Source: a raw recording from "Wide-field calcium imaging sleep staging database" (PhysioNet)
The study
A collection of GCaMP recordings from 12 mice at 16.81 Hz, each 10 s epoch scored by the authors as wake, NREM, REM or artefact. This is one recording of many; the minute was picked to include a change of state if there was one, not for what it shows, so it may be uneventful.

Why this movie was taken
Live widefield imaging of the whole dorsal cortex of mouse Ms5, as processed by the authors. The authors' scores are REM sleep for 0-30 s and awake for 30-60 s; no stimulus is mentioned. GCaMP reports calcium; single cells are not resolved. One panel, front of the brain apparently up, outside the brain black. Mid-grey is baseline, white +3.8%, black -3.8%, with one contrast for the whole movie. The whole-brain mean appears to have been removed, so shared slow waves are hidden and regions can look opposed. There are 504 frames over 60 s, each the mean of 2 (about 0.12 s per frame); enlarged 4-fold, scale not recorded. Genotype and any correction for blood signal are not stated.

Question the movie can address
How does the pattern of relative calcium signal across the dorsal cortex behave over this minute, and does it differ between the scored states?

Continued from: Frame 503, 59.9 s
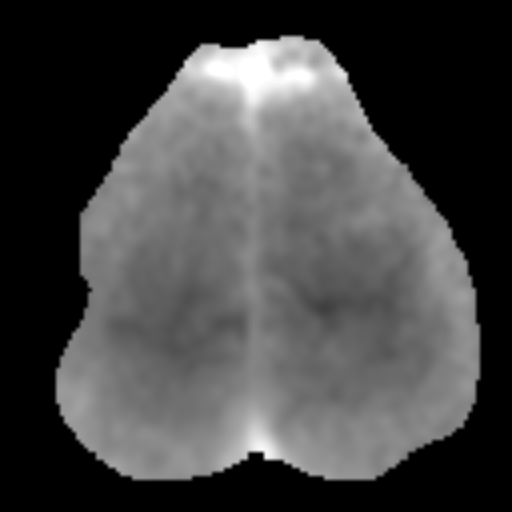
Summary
The dorsal cortex's GCaMP signal pools calcium from many neurons. Blood overlying them absorbs light, and arousal normally changes both neuronal activity and vessel calibre. Because the mean is apparently removed, only differences between areas remain.

In scored REM (0-30 s), the cortex stayed near baseline. Frontal and midline lows deepened and faded over seconds (troughs near 1.1, 6.8, 17.5, 22.2 and 27.1 s, the last about −1.8%), with a slight parietal rise on both sides. From about 32 s, in scored waking, this pattern was amplified: part of the frontal band fell to or below −3.8% and branching parietal lines were bright. It eased near 35 s, rebuilt by 38.6 s and fell away abruptly and unevenly at 41.6-41.7 s.

By 42.2 s the pattern had reversed. Somatosensory and parietal cortex then went low on both sides repeatedly (42.6, 44.7-45.3, 48-49.5, 53.7, 55.8 and 59.5 s) while the midline stood high. The frontal pole rose with it, to about +2% at 42.6 and 49.4 s and about +3% at 56.4 and 59.5 s. The fixed, vessel-like geography points to blood volume or slight brain movement, probably mixed with neuronal calcium.

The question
The movie answers partly. Largely one fixed map, swinging in both signs, carries about 80% of the variance. It clearly differed between scored states in amplitude and sign: REM gave modest, recurring frontal-midline lows (1.1, 17.5, 27.1 s), whereas scored waking gave larger swings of both signs (32.2, 55.8, 59.5 s). No single map marks waking, because its first 12 s mostly exaggerated the REM geography and the reversal came only from 42 s. In another mouse of this collection, also scored REM then awake, large bilateral posterior lows with a bright midline already occurred during REM. The large change began about 2 s after the scored boundary, but 10 s epochs cannot fix the moment of awakening. One transition cannot show that state caused the difference. Shared activity is hidden, and calcium, blood and movement are not separated.

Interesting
1. The clearest parietal lines bright at 32.2 s were dark in the same places at 55.8 and 59.5 s, while the frontal and midline signal reversed too. The same lines appear both bright and dark in another recording of this mouse, so they are probably fixed vessels. They may have constricted near waking, as arterioles do after REM in other work (PMC7758068), and dilated later; tilt or focus change remains possible, a plain sideways shift less so. I am confident of the inversion, not its cause. Reflectance imaging of haemoglobin and frame registration would separate these.

2. Somatosensory and parietal cortex showed a smooth bilateral dip only from about 42 s, at times without a matching frontal rise (44 and 46.4 s). It could mark a quieter waking substate, with less somatosensory activity. Confidence is low; test with the mean restored, haemoglobin correction, and whisking, pupil and movement records.

3. Posterolateral cortex in one hemisphere, probably lateral visual areas, brightened slowly from about 36 s to a peak near 40.7 s and was still raised at 41.7 s after the abrupt frontal step. It may be local activation. Confidence is low; test with visual-area mapping, local electrodes and a calcium-independent fluorophore control.

